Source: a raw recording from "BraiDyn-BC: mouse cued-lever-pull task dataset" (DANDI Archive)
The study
Wide-field calcium imaging of the dorsal cortex was combined with behavioural measurements while 25 water-restricted, head-fixed mice learned over 15 sessions to pull a lever after a tone for water. The collection was made to relate cortex-wide activity to movement and learning; mice were also imaged at rest and under anaesthesia with sensory stimulation.

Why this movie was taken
It is an awake resting recording after training day 7, with the mouse satiated. The lever is free, with no tones or rewards. Male VGluT1-Cre::Ai162, 133 days old; GCaMP6s in excitatory neurons reports population calcium through intact skull, not single cells. Left panel: blue-excited fluorescence, fixed contrast. Right: blue minus violet dF/F (some vessel signal may remain), against each pixel's 25th percentile in the clip, -7.0% (black) to +31.7% (white). Olfactory bulbs top, visual cortex bottom, left hemisphere left; may be rotated or mirrored. Excerpt 0-59.4 s, 199 frames, 9 raw frames averaged in each (about 0.3 s). Pulls: 14.8-15.1, 19.7-20.0, 29.4-29.8, 36.5-36.9, 37.3, 44.6-44.9, 50.1-50.6 s. Licks: 14.9, 29.5-29.8, 44.8, 50.3-50.5 s. Load-sensor body movement was also recorded. Spatial scale not recorded.

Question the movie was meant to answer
How is activity distributed across the dorsal cortex over time without task cues, and does it relate to spontaneous pulls, licks or body movement?

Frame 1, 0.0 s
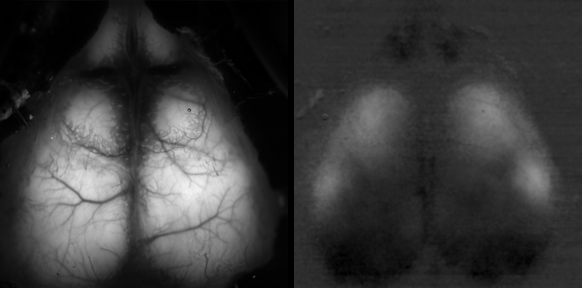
The excitatory neurons of the dorsal cortex are being filmed through intact skull, from the olfactory bulbs back to visual cortex, with dark surface vessels and the midline sinus crossing the raw fluorescence. When these cells spike or receive strong input, calcium enters and GCaMP6s brightens, so each pixel sums many cell bodies and a dense neuropil. The indicator takes hundreds of milliseconds to decay, which blurs fast spiking into slower swells. Long-range and callosal connections, shared thalamic input and arousal-linked neuromodulation normally coordinate the areas and the two hemispheres. With no tones and a satiated mouse, the recording asks which patterns the cortex generates by itself and which accompany spontaneous pulls, licks or body movement.

The cortex is already active, and in a patterned way. Calcium is raised symmetrically in frontal cortex, probably secondary and primary motor areas, and in a separate lateral patch on each side, probably face or mouth somatosensory cortex, stronger in one hemisphere. Medial parietal and retrosplenial cortex sit low, and visual cortex is lowest, at or below its baseline. No pull or lick is logged here, so this frontal-lateral state could reflect unlogged facial or postural movement, or internally generated activity; one frame cannot separate them.

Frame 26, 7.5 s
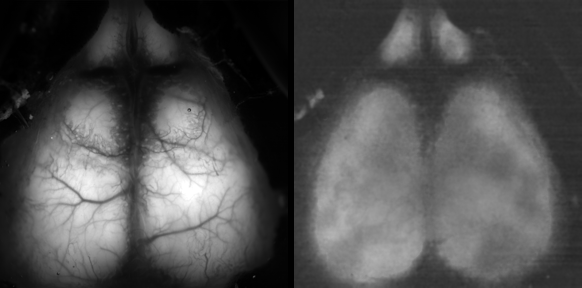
The cortex moves through several bilateral patterns and then switches, within about a second, into a dorsal-wide active state. Visual cortex climbs steeply from its low by 0.9 s, and frontal and lateral face areas are raised with it then and again at 1.5 s, so these territories can be active together. Frontal cortex drops at 1.2 s and from 1.8 s stays low until 3.3-3.6 s, while the face patches, especially the right one, outlast it. By 5.1-6.3 s the frontal-lateral pattern is back with posterior areas near baseline. It therefore recurs; anterolateral frontal cortex tends to move opposite to visual cortex, but medial frontal cortex shows no such relation.

At 7.5 s calcium is high from frontal to visual cortex in both hemispheres, and in the olfactory bulbs, where VGluT1 mitral and tufted cells may be responding to sniffing. No pull or lick is logged, but the load sensor averages 1.3 times its session mean over 6-8 s, against 0.3-0.6 earlier. In other mice cholinergic and noradrenergic axons across dorsal cortex track whisking and locomotion (PMC10238096), so movement-linked arousal is a likely driver. Material outside the brain also brightens, so scattered light or slight motion may add a little, but the empty background barely changes.

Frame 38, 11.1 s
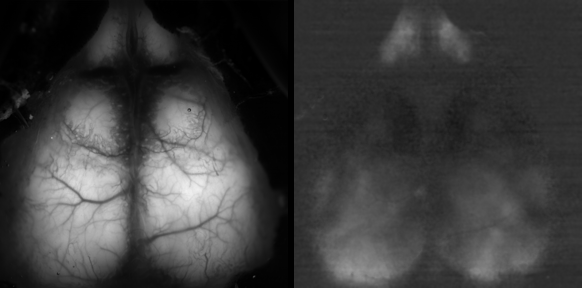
The cortex leaves the dorsal-wide state within about 0.6 s, and activity concentrates posteriorly: frontal cortex falls first, while parietal, probably limb-trunk somatosensory, and visual areas stay high. At 8.1 s this is lopsided, with an intense lateral band in the left hemisphere (28%, against 15% at the matching place on the right) but a rounder central patch in the right, so shared arousal alone is not enough; local sensory or motor drive probably adds to it. Frontal cortex and the right face area are low by 8.7 s and the left face area by 9.0 s, roughly the inverse of the earlier frontal-lateral pattern.

Calcium dips at 9.0-9.3 s, rebounds posteriorly at 9.9 s, and by 10.5 s is strongest in visual cortex, with frontal and face areas weakly raised again until 10.8 s. At 11.1 s only a modest posterior elevation remains over a quiet frontal cortex, and the olfactory bulbs outlast the frontal activity.

No pull or lick is logged, but body movement is well above the session mean (2.3 times over 8-10 s), which fits somatosensory drive without the lever. Midline vessels brighten at 7.8 and 9.9 s, and debris outside the brain varies with the overall level, so movement or blood may inflate these swings; the regional contrasts are firmer evidence.

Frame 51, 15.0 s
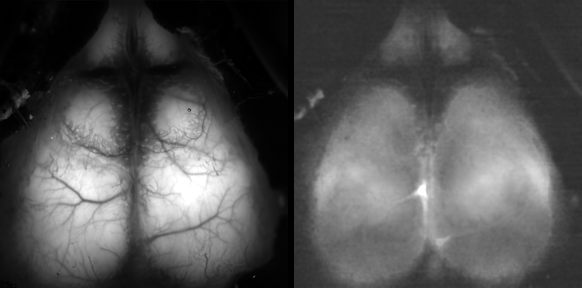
The cortex builds the frontal-lateral state again and then, with the first logged pull and lick, switches to dorsal-wide activity. Activity first sinks at 11.7 s, leaving small anterolateral frontal patches. The frontal-lateral pattern then appears at 12.3 s, collapses by 13.2 s, and returns at 13.8-14.4 s with stronger face patches and visual cortex low.

This build-up precedes the pull while the load sensor records little body movement (0.3 of the session mean over 12-14 s), so it could be motor preparation or facial movement too light for that sensor. It is not pull-specific: the same pattern came before the unlogged 7.5 s switch, and at 12.3 s it faded without one.

By 14.7-15.0 s calcium is high across both hemispheres and the olfactory bulbs have recovered, as body movement jumps to 3.0 times the mean (14-16 s). The strongest cortical rise at 15.0 s is a bilateral somatosensory band, probably limb, trunk and whisker areas receiving movement feedback on top of arousal.

The midline sinus and its draining veins are brightest of all. That signal is not neuronal; the brain image does not shift measurably, so a brief change of venous blood during movement is likelier than displacement, and it may inflate the global amplitude.

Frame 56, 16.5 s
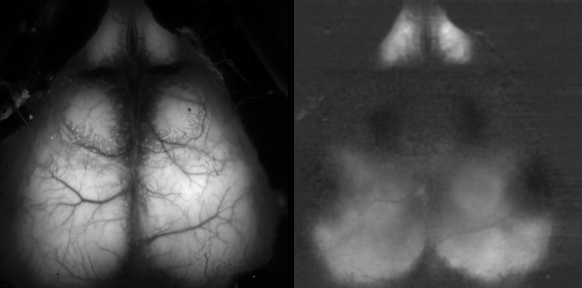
The cortex winds down from the pull-associated state in a set order, with activity shifting from somatosensory to visual cortex. Calcium in the probable limb-trunk and whisker areas peaks at 15.3-15.6 s, just after the lever is released, fitting sensory feedback from the movement. Frontal cortex fades from 15.6 s and is near baseline by 16.2 s, losing more than half of its signal in 0.3 s. A calcium indicator as slow as GCaMP6s took about 0.6 s to halve in visual cortex in other work (PMC4846379), so spiking probably stopped abruptly and leftover blood absorption steepened the fall. By 16.5 s visual cortex is the most active cortical region, while the frontal and face patches sit at about baseline, darker than their surroundings.

The olfactory bulbs climb from 15.6 s as frontal cortex falls, peak near 16.2 s and stay high, perhaps because of sniffing.

The 7.5-11.1 s episode ran a similar course without a pull, including the left band and rounder right patch at the somatosensory stage. Body movement was above the session mean in both, so this sequence probably follows a broader movement or arousal bout. Debris and sinus signals have largely faded, making the final pattern more trustworthy.

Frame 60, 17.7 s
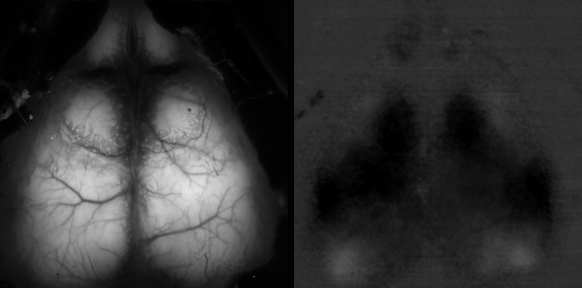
The cortex completes its wind-down into a broad quiet state about 2.6 s after lever release. Frontal cortex drops sharply by 16.8 s while visual cortex and the olfactory bulbs are still raised. Somatosensory areas sink next, and by 17.7 s visual cortex keeps only a weak posterolateral patch in each hemisphere. The bulbs are already past their peak: at 16.8 s they hold about 60% of it, then fall steeply and reach baseline by 17.7 s, perhaps as sniffing subsides.

A bilateral anterolateral frontal strip, possibly orofacial motor cortex, rises briefly at 17.1 s while medial frontal cortex stays low. Similar patches appeared in the 11.7 s lull, so these two frontal territories are partly separable. No lick or pull is logged.

Medial frontal, lateral face and left somatosensory areas are now well below baseline. Withdrawal of movement- and arousal-related drive probably explains much of this, as body movement is falling back (0.9 of the session mean over 16-18 s). The baseline is each place's own lower quartile, so these areas are at the bottom of their usual range rather than below rest, and incompletely corrected blood absorption could deepen the dip. The movie does not prove active inhibition.

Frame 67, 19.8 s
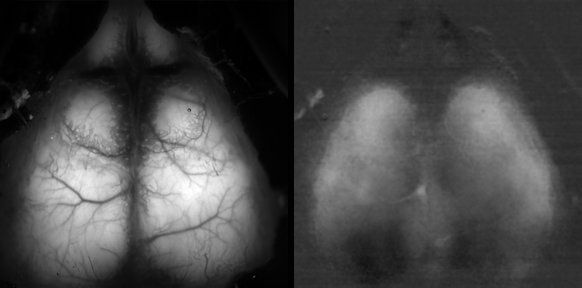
The cortex climbs out of its quiet state in two steps and enters the second logged pull. The anterolateral frontal strip leads again at 18.0-18.3 s, while somatosensory areas are still low. By 18.6 s activity spans the frontal and lateral cortex on both sides, but by 19.2-19.5 s it has contracted into the familiar frontal-lateral pattern, with visual cortex well below baseline. A small extra focus appears only in left somatosensory cortex, perhaps local limb or whisker input.

At 19.8 s, during the pull, frontal and lateral activity surges and spreads between those patches. The frontal-lateral pattern has now preceded both pulls, fitting motor preparation, although it has also occurred without one.

Unlike at 15.0 s, visual cortex and the olfactory bulbs are still low and no lick is logged. Body movement is also slight (0.5 of the session mean over 18-20 s, against 3.0 around the first pull). The lever can therefore be pulled with little whole-body movement, and the earlier breadth probably reflected that larger movement with its arousal and licking rather than the pull itself. The sinus and debris brighten again, so movement probably inflates the amplitude somewhat.

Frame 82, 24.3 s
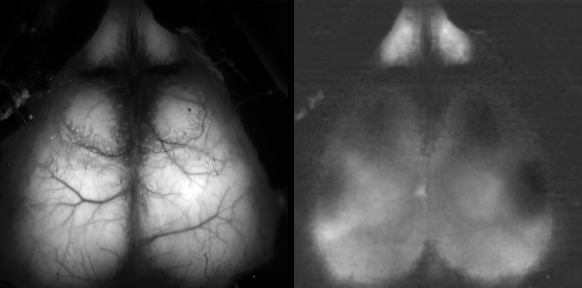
The cortex runs a small version of the usual handover after the second pull, then enters a posterior state without one. At 20.1 s, just after release, activity is moderately raised everywhere, and the somatosensory areas peak at about 12%, half their level after the first pull. Frontal calcium collapses by 20.4 s, visual cortex peaks at 20.4-20.7 s, and frontal cortex is well below baseline at 21.0 s. Most of the cortex is quiet by 21.3 s, about 1.3 s after release against 2.6 s for the first pull; the smaller preceding activation may explain the faster return.

Anterolateral frontal patches reappear at 22.2 s. A weak rise then touches the whole dorsal cortex at 22.5 s and becomes posterior by 22.8 s, with the olfactory bulbs joining. Activity dips at 23.4 s and returns stronger at 24.3 s, while lateral frontal and lateral face areas stay low. The bulbs are now among the most active regions, and the left band and rounder right patch recur. No pull or lick is logged, but body movement is raised (1.5 times the session mean over 22-24 s, 4.2 over 24-26 s), so bouts of body movement, perhaps with sniffing, probably drive this.

The posterior state therefore does not need a strong frontal burst first. Midline vessels brighten with each pulse, so movement or blood may add to its size.

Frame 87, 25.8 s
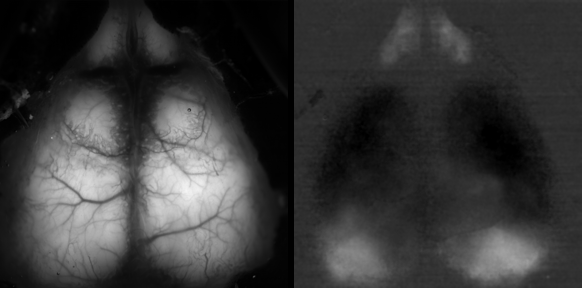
The cortex closes its posterior state in the same order as after the first pull, ending with visual cortex almost alone. Calcium peaks at 24.6 s, when frontal cortex joins only weakly, then falls first in frontal areas (24.9 s). The somatosensory areas start down at the same time and drop steeply from 25.2 s, including the left band and the rounder right patch. By 25.8 s a compact patch, probably primary visual cortex, stays raised in each hemisphere. No large frontal burst or logged pull came before, so this order depends on neither. What did accompany it is the strongest body movement so far (4.2 times the session mean over 24-26 s), so movement with its arousal is the likelier trigger.

The olfactory bulbs peak with the cortex but fade steeply from 25.2 s, earlier than visual cortex. If sniffing drove them, that drive has probably ended while visual activity persists, perhaps through visual input or slower arousal.

Frontal and lateral cortex sink well below baseline, about as low as after the second pull. Reduced excitation probably contributes, but delayed blood-volume changes could exaggerate it, and debris darkening in the same frames suggests some movement.

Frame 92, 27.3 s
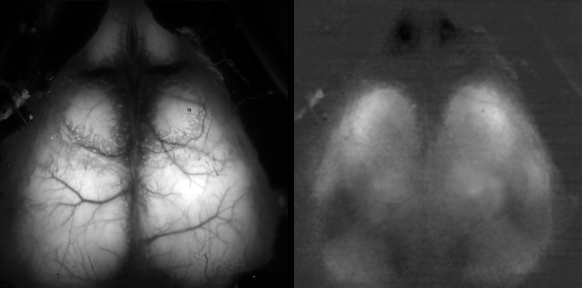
The cortex flips from its posterior state to a frontal one by recruiting anterolateral frontal cortex first, then medial frontal and somatosensory areas. The probable orofacial strip rises from well below baseline on both sides by 26.1 s, while visual cortex still holds some activity, so the two territories can overlap rather than simply alternate. The strip weakens slightly at 26.7 s as medial frontal cortex joins, then both strengthen by 27.0 s. A small focus in right somatosensory cortex, clearest at 26.7 s, precedes a left counterpart at 27.3 s; staggered limb or trunk input is my guess. Visual cortex fades by 27.0 s and recovers only weakly.

No pull or lick is logged, the next pull is 2 s away, and the load sensor shows little body movement (0.4 of the session mean over 26-28 s). This strong frontal activity therefore has no whole-body movement behind it; facial movement too light for the sensor, or internally generated activity, is likelier than a postural shift or immediate pull preparation. The olfactory bulbs fall below baseline at 26.1 s and stay there. That drop is faster than GCaMP6s decay alone should allow, so movement or blood probably contributes, especially as debris shifts too.

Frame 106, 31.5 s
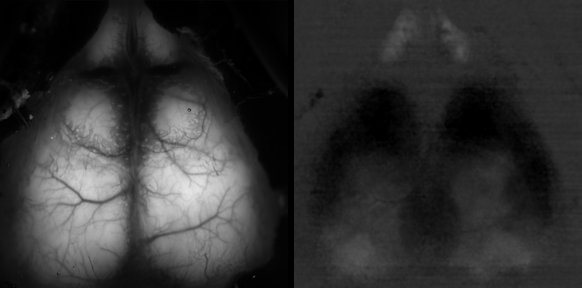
The cortex passes through a third pull and repeats the course of the first: a dorsal-wide burst, a somatosensory peak, then a posterior wind-down. The frontal-lateral pattern is strong at 27.9 s, with paired medial somatosensory foci, and weakens by 28.8 s. Anterolateral frontal and left somatosensory areas then climb again at 29.1 s, just before the lever moves. The state is thus not one steady build-up, but a brief rise immediately before the pull still fits motor preparation or early movement.

At 29.4 s, as the pull begins, calcium rises across both hemispheres. The probable limb-trunk and whisker areas peak near 30.0 s, just after release, again fitting movement feedback. Both pulls with licks have recruited a strong dorsal-wide state and the lick-free one only a weak one. Body movement differs in the same way (1.2-1.3 times the session mean over 28-32 s, against 0.5 around the lick-free pull), so licking and body movement cannot be separated here.

The olfactory bulbs peak at 30.6-30.9 s, as frontal cortex falls to and below baseline. By 31.5 s frontal, lateral and retrosplenial areas are deeply low and only weak visual patches remain. The sinus flare and the debris turning from bright to dark suggest that movement or blood exaggerates both the burst and the trough.

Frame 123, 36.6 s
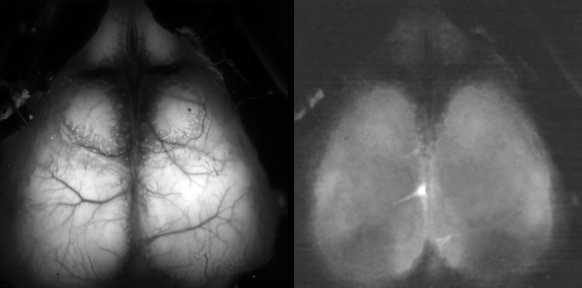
The cortex rebuilds from its trough and enters the fourth pull with widespread activity. The anterolateral frontal strip leads again, raised on both sides by 32.1 s and stronger at 32.4 s. It collapses at 32.7-33.0 s, leaving a left somatosensory focus and weak posterior activity, and returns as small patches at 33.3 s as the olfactory bulbs fall below baseline. From 33.9 to 34.8 s medial frontal and lateral face areas strengthen in steps while visual cortex stays low. By 35.4 s the face patches are intense, the left most, and by 36.0 s medial parietal-retrosplenial cortex has risen too. Body movement is slight throughout (0.3-0.4 of the session mean over 32-36 s), so facial movement or internally generated activity explains this better than posture.

At 36.6 s, just after pull onset, calcium jumps across both hemispheres, strongest in frontal and lateral cortex. Medial posterior cortex joins, but lateral visual cortex lags and the bulbs rise only slightly. No lick is logged, so my suggested link between licking and the dorsal-wide state is weakened; body movement does rise (1.7 over 36-38 s), so movement with arousal may be enough. The sinus and a draining vein flare sharply, so blood or movement probably inflates this jump.

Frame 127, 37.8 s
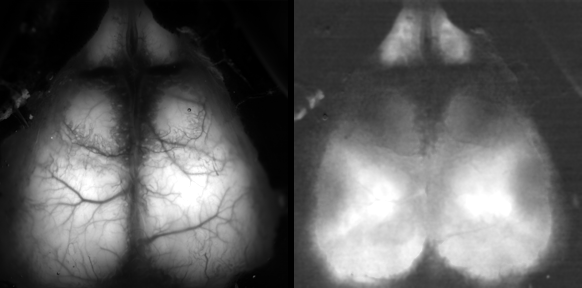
The cortex hands activity from frontal-lateral to somatosensory and then visual areas within about a second, the familiar order at roughly a quarter greater strength. As the fourth pull ends at 36.9 s, the probable limb-trunk and whisker areas rise, again as a left band and a rounder right patch. They climb to the display ceiling in their cores by 37.5 s, fitting movement feedback on top of arousal. By 37.8 s the most intense zone has moved back toward parietal cortex and visual cortex reaches its highest level yet, while frontal cortex fades and the lateral face areas begin to.

A brief fifth pull at 37.3 s falls within this frontal decline. Frontal cortex is still well raised then (about 12%), but no new surge appears, so pulling does not need a fresh frontal-lateral build-up at this resolution. Its feedback may add to the somatosensory peak.

The olfactory bulbs brighten steeply from 37.2 s without a logged lick, probably with sniffing. The sinus flare collapses by 37.2 s while cortical calcium keeps climbing, so whatever causes the flare does not explain this rise.

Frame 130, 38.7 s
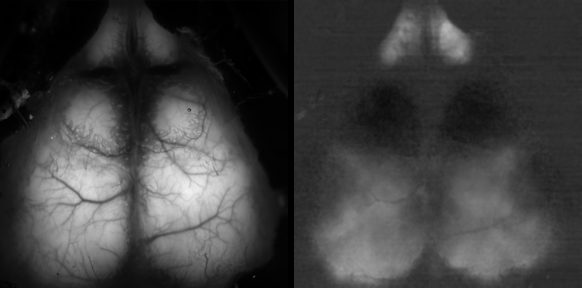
The cortex winds down from its strongest burst so far, again from front to back, about 1.4 s after the fifth pull. Anterolateral frontal cortex reaches baseline first, by 38.1 s, and is below it at 38.4 s, while medial frontal cortex keeps a little activity until then. The probable orofacial strip, which has often led the rises, therefore leads this fall too, supporting two partly separable frontal territories.

Somatosensory and parietal calcium leaves its ceiling at 38.1 s, with the left band and rounder right patch fading in place. Visual cortex holds longer, then drops sharply by 38.7 s, leaving a moderate posterior elevation. Somatosensory cortex roughly halves within 0.3-0.4 s, faster than GCaMP6s alone should fade. Spiking therefore probably dropped across these areas, with returning blood absorption adding to the fall.

The olfactory bulbs outlast most of the cortex, and the right one is now as bright as the strongest visual cortex or brighter, ahead of the left. Continued sniffing is my guess, though no breathing is logged. Surface veins now stand out as dark lines, so residual blood absorption may deepen the frontal trough.

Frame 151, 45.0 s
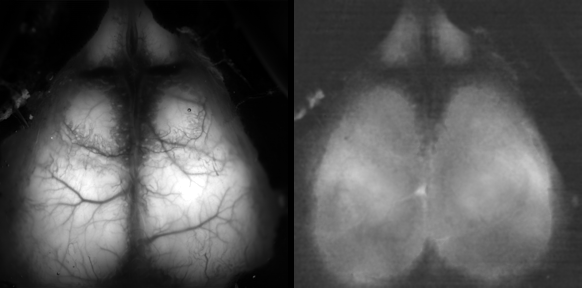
The cortex finishes its wind-down, rebuilds the frontal-lateral state and enters the sixth logged pull with dorsal-wide activity. By 39.6 s frontal and lateral cortex are deeply low, weak visual patches remain, stronger in the right hemisphere, and the olfactory bulbs have fallen to near baseline. The trough is deepest at 40.2 s, when somatosensory areas join it. A modest bilateral somatosensory rise follows at 40.8 s with no logged pull or lick. Body movement is slight (0.4 of the session mean over 40-42 s), so a small limb or whisker movement, or internally generated activity, fits better than a postural shift.

Anterolateral frontal and face areas rise at 41.7 s while visual cortex sinks. Small paired somatosensory foci join at 42.6 s. By 43.8 s the frontal activity is more medial, visual cortex has recovered to about baseline, and the right face area is strongest, possibly reflecting lopsided whisker or facial input. All of this again happens with little body movement (0.4 over 42-44 s).

The burst starts at 44.7 s, during the pull. At 45.0 s, just after release and the 44.8 s lick, calcium is high in both hemispheres and the bulbs, strongest in somatosensory and lateral areas, consistent with movement feedback plus arousal (body movement 1.9 over 44-46 s). The sinus and debris brighten again, so movement probably inflates this surge.

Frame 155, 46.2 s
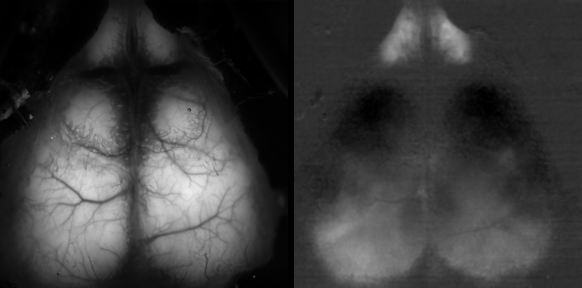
The cortex hands the sixth pull's activity back from frontal to somatosensory to visual areas, reaching the posterior state about 1.3 s after release. The probable limb-trunk areas peak on both sides at 45.3 s and stay high at 45.6 s while frontal cortex is already falling, again fitting movement feedback. Here both hemispheres show a medial patch with an anterolateral extension, so the left-band, round-right asymmetry varies in degree.

Anterolateral frontal cortex sinks below baseline first, by 45.9 s, and the trough is deep by 46.2 s. Visual cortex now dominates, with a strip along its anterolateral edge, stronger on the left, perhaps higher visual or posterior whisker cortex. Retrosplenial cortex stays lower, so the posterior state is not uniform.

The olfactory bulbs strengthen as frontal cortex falls, peak at 45.9 s while still below the brightest left lateral cortex, and by 46.2 s are level with the most active cortex because they fade more slowly; sniffing after the lick is my guess. The sinus flare vanishes by 45.3 s while somatosensory cortex and the bulbs rise, favouring neuronal activity there; delayed blood absorption could still deepen the frontal trough.

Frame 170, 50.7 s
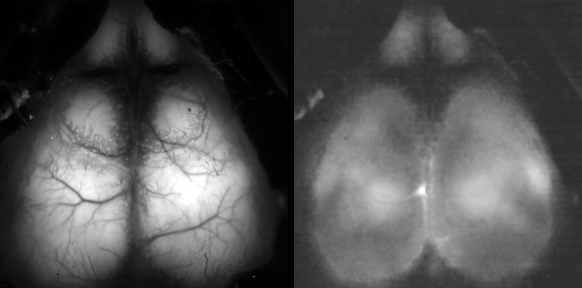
The cortex drops into a deep trough, rebuilds the frontal-lateral state and enters the seventh logged pull with another dorsal-wide burst. By 46.8 s frontal, lateral and somatosensory calcium is far below baseline, with weak visual patches remaining and the olfactory bulbs fading. Anterolateral frontal cortex is above baseline by 47.7 s. Slow blood changes alone are unlikely to reverse that fast, so renewed excitation probably drives this recovery.

The face patches then activate unequally: left first at 48.6 s, both at 49.2 s, and right stronger at 49.8 s. Separate whisker or facial input to each side is my guess, since a shared arousal signal would not switch hemispheres. Frontal activity stays moderate rather than ramping up before the pull, again arguing against simple preparation.

At 50.7 s, just after release and the licks, paired probable limb-trunk areas and the right face area are strongest, fitting movement feedback, while a medial frontal zone lags its surroundings. The bulbs rise too. The sinus flare warns that movement inflates the burst.

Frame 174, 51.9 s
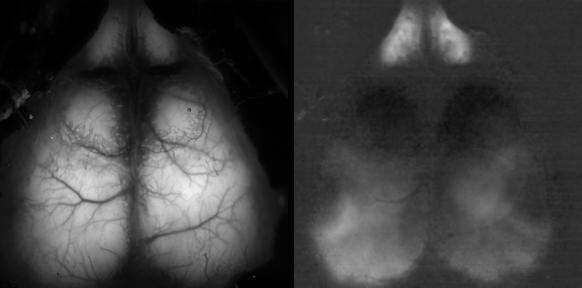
The cortex hands the seventh pull's activity from frontal-lateral to somatosensory and then visual areas, reaching the posterior state about 1.3 s after release, as after the sixth pull. The right face area and anterolateral frontal cortex peak at 51.0 s, perhaps with continuing orofacial movement after the last lick. The face area then collapses by 51.6 s, while the neighbouring limb-trunk patch persists, so these body representations probably lose their drive at different times. Medial and anterolateral frontal cortex both come close to baseline at 51.6 s, so the anterolateral-first fall is not obligatory.

By 51.9 s frontal cortex is below baseline and visual cortex leads, with the strip along its anterolateral edge again stronger on the left. The right limb-trunk patch lingers. The olfactory bulbs climb to a peak at 51.3 s, just after the somatosensory one, and have eased only slightly by 51.9 s, probably with sniffing. Body movement is high over this period (2.3 times the session mean over 50-52 s).

The sinus flare vanishes at 51.0 s, returns at 51.3 s and vanishes again, yet cortical calcium is high at 51.0 s without it. The flare therefore probably marks brief movements or venous shifts rather than setting the burst's size.

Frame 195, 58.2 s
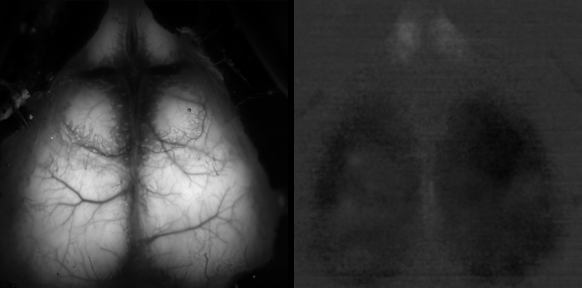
The cortex falls into its post-pull trough, then rebuilds the frontal-lateral state without another logged pull or lick. By 52.8 s frontal and lateral cortex are deeply below baseline and weak visual patches remain, left stronger, as the olfactory bulbs fade. At 54.0-54.3 s frontal cortex and the face areas are active, the right face area much more than the left, while visual cortex and the bulbs are low. This state persists at 55.2 s, then shrinks to an anterolateral strip by 56.1 s, with medial frontal cortex low again. It subsides without a pull and with little body movement (0.4 of the session mean over 52-56 s), so facial movement or internally generated activity fits better than pull preparation.

At 57.0 s a modest, widespread rise includes somatosensory cortex, visual cortex more on the left, and a right face focus, perhaps from a small movement (0.7 over 56-58 s). It then moves back in miniature: at 57.3-57.6 s frontal cortex falls to baseline and below, while a left lateral parietal band, left visual cortex and the bulbs hold 5-9%. Even a weak widespread rise can therefore be followed by a posterior tail, here mostly in the left hemisphere. By 58.2 s the whole cortex is low, the right anterolateral region lowest, while the bulbs stay slightly raised.

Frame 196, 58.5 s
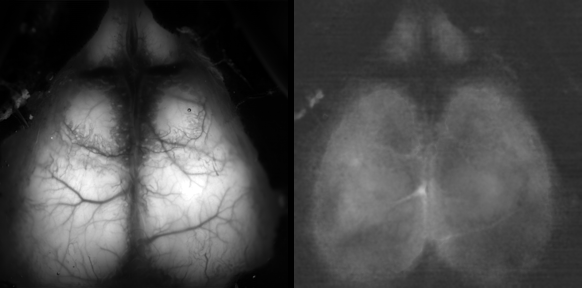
The cortex jumps from its whole-cortex low to a dorsal-wide active state within a single 0.3 s step, with no logged pull or lick; the last pull ended about 8 s ago. Calcium rises in both hemispheres, most in the probable limb-trunk and whisker areas, broad on the left and rounder on the right. The frontal rim and lateral cortex join, while medial frontal zones on both sides and parts of visual cortex lag, and the olfactory bulbs rise only modestly.

The frontal-lateral state did not hold just before this burst, so a dorsal-wide rise does not need that lead-in. The load sensor averages 1.6 times its session mean over 58-60 s, up from 0.7, so a body movement that did not involve the lever, with arousal, is the likeliest trigger. Its timing within those 2 s is unknown, but somatosensory areas lead in strength, and excitatory spiking can raise GCaMP6s this quickly.

The sinus and its draining veins flare and debris outside the brain brightens too. Movement or blood therefore probably inflates the uniform part of the jump, and the regional contrasts are safer evidence of neuronal activity.

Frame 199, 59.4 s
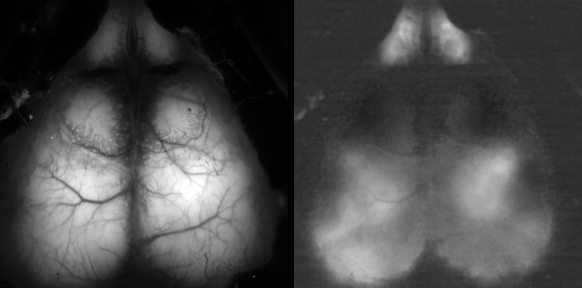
The cortex carries this unlogged burst through the same front-to-back handover that followed the pulls. Probable limb-trunk and whisker areas rise to a peak at 59.1 s, as the left band and rounder right patch, and both have eased slightly by 59.4 s, the left more. Anterolateral frontal cortex falls from 59.1 s and is at or just below baseline at 59.4 s, with a medial remnant still above it. Visual cortex climbs to 59.1 s and nearly holds, more on the left.

The olfactory bulbs climb to become among the most active regions, probably with sniffing. The sinus flare is nearly gone at 58.8 s while somatosensory calcium and the bulbs rise, favouring neuronal activity; surface veins turn dark by 59.4 s, so blood absorption may deepen the frontal fall.

Across this excerpt, all seven pulls began with frontal activity above baseline, the fifth while it was declining, but similar bursts and handovers occurred without pulls or licks. In the 2 s load-sensor averages, somatosensory, visual and bulb calcium rise and fall with body movement (correlations 0.84-0.89) while frontal calcium does not (0.05). Body movement and its arousal are therefore likelier drivers of the bursts than the lever action itself.

